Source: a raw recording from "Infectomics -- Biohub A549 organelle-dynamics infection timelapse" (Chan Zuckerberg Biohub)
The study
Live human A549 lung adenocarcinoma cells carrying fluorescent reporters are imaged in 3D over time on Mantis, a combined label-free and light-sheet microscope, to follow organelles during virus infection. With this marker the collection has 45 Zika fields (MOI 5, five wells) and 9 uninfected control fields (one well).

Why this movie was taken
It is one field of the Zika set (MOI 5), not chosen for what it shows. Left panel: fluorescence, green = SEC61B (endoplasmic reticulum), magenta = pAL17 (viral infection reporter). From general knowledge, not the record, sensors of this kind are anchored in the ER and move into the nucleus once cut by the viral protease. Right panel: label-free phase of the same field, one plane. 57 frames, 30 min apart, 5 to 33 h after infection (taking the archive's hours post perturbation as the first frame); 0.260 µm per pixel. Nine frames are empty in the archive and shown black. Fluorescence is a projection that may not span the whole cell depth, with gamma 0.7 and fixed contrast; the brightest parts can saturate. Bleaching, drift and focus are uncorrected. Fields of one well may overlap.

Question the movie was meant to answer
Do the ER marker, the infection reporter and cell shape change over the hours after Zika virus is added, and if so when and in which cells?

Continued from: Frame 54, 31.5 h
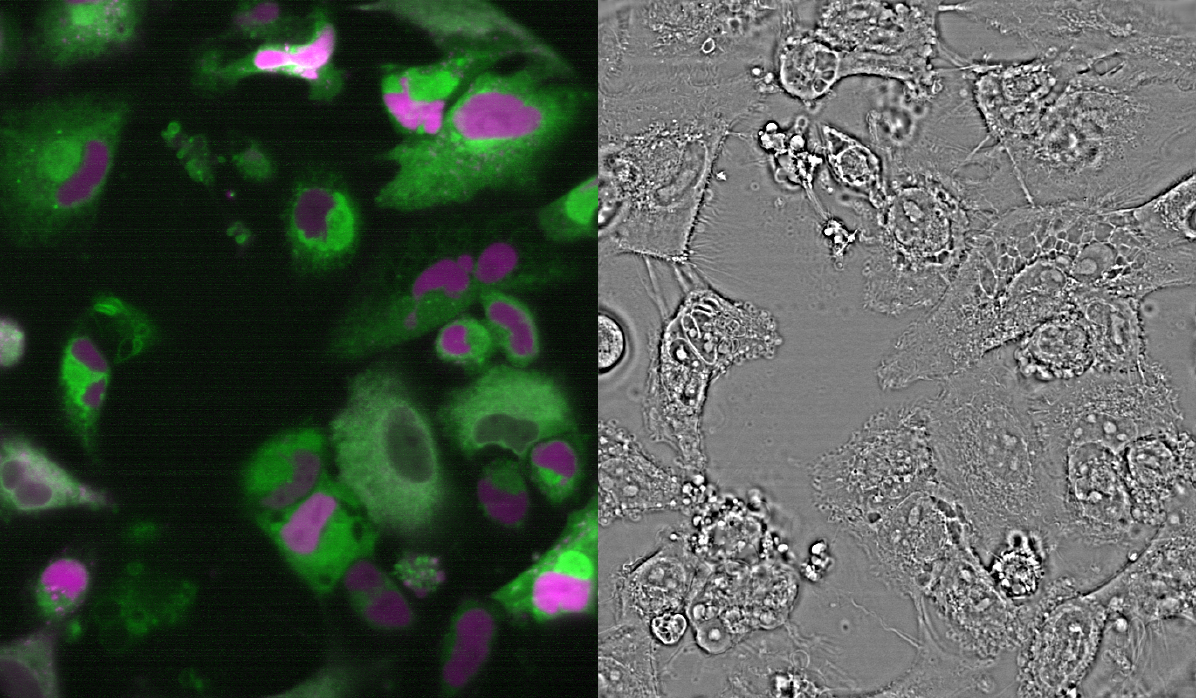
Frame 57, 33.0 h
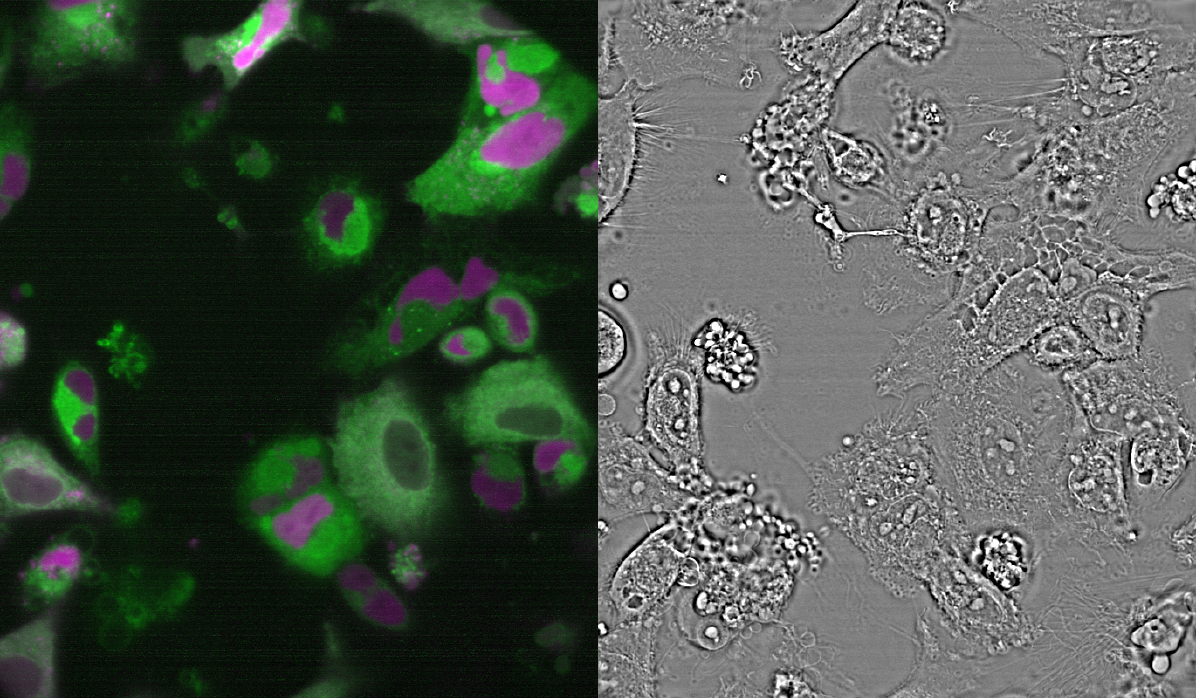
Cell failure continues to the end. The left vacuolated extension contracts by 32.0 h and is a cluster of ER-filled blebs by 32.5 h. The attached body with the two-lobed nucleus survives, and the extension is probably the separate, sensor-poor cell that moved in from the left edge near 17–18 h. A SEC61B-bright cell at the right edge also breaks into blebs, some containing pAL17, which fits apoptosis.

In the upper-right pair, both nuclei stay pAL17-rich. The lower nucleus is the clearest late conversion: dimmer than its cytoplasm at 23.5 h, it is now about six times brighter and nearly four times its earlier level, in a cell that remained spread. Viral cleavage is the best explanation, perhaps after a later round of infection. The upper nucleus wraps around ER globules. At lower left, the small cell's nucleus turns ragged and dimmer as SEC61B mixes into its outline, probably late injury. Right of centre, the small cell rounds and sheds an ER-filled bleb at 32.0 h, then regains a smaller, visible nucleus.

By now most surviving cells combine nuclear pAL17 with dense ER, while the pale pair keeps cytoplasmic sensor and a spread shape. Recent deaths in cells without sensor cannot be assigned to virus by this reporter.

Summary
SEC61B marks the ER, where Zika is known to make its polyprotein and cut it with a viral protease. pAL17 probably leaves the ER for the nucleus when that protease cuts it. From 5 to 11 h the cells migrated and divided repeatedly, reimporting nuclear pAL17 after mitosis.

Nuclear pAL17 began to climb between about 7 and 10 h, first in two lower-right sisters, then widely. In the large, flat, multinucleate upper cell, the nucleus-to-cytoplasm ratio went from 0.6 at 5.0 h to 1.0 at 9.5 h and 2.9 at 14.0 h. Across outlined nuclei the median ratio was about 1.0 at 8.5 h, 1.6 at 11.5 h and 2.4 at 14.0 h. Others converted later: a lower-centre cell from 14 h and an upper-right cell from about 24 h.

From 13.5 h SEC61B gathered into globules beside cupped or lobed nuclei, more widely by 23.5 h. Collapse and blebbing became frequent after about 21 h, and the area covered by labelled cells fell from about 80% to 45%. Individual cells collapsed within 30–60 min.

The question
Largely answered for this field. All three readouts change, in order: pAL17 enters many nuclei between 8.5 and 14.0 h, ER clumping and nuclear deformation spread from 14.0 to 23.5 h, and death rises late. In two uninfected fields the median nuclear ratio stayed between 0.6 and 1.0 to 33 h, ER stayed free of large globules and cover grew to 80–90%, although pAL17 also dimmed. A Zika field from another well repeated the nuclear rise on the same schedule. Slow leakage and bleaching are therefore poor explanations, and a sensor of this design behaves alike in dengue infection, starting near 8 h (PMC9640912). Viral cleavage fits best, but there is no viral stain, and all controls share one well.

The response is not uniform. The pale lower-centre pair keeps cytoplasmic pAL17, largely even ER and a spread shape to 33.0 h. Several dying cells had converted first, at least one had not, and a few carried almost no sensor and cannot report infection.

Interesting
1. ER masses sit in nuclear cups and lobes (14.0, 23.5 and 33.0 h), and one converted cell forms an ER ring like the toroidal Zika compartment described elsewhere (PMC13517270). Uninfected cells also have lobed nuclei, and one pale cell's indentation reversed, so lobing alone is not a viral sign; large ER globules with emptied cytoplasmic pAL17 are the better one. Test with dsRNA and NS3 staining, lamin imaging and electron microscopy.

2. Conversion is spread over more than 15 h between neighbours, and the pale pair resists to the end. Late cells may have been infected by a second round, protected by interferon, or slow to start replication. The timing is clear, the reason a guess. Stain the same cells for viral RNA and an interferon-induced protein, and repeat with JAK inhibition.

3. I could find no division after 11.0 h, when nuclear pAL17 was rising, whereas an uninfected field still had round mitotic cells at 17.5 h and rounded cells late in the movie. Infection may block mitotic entry; crowding explains it less well, because the uninfected cells became as dense. Numbers are small, so confidence is moderate. Count mitoses across all 45 Zika and nine control fields, then add a cell-cycle reporter and a protease inhibitor.

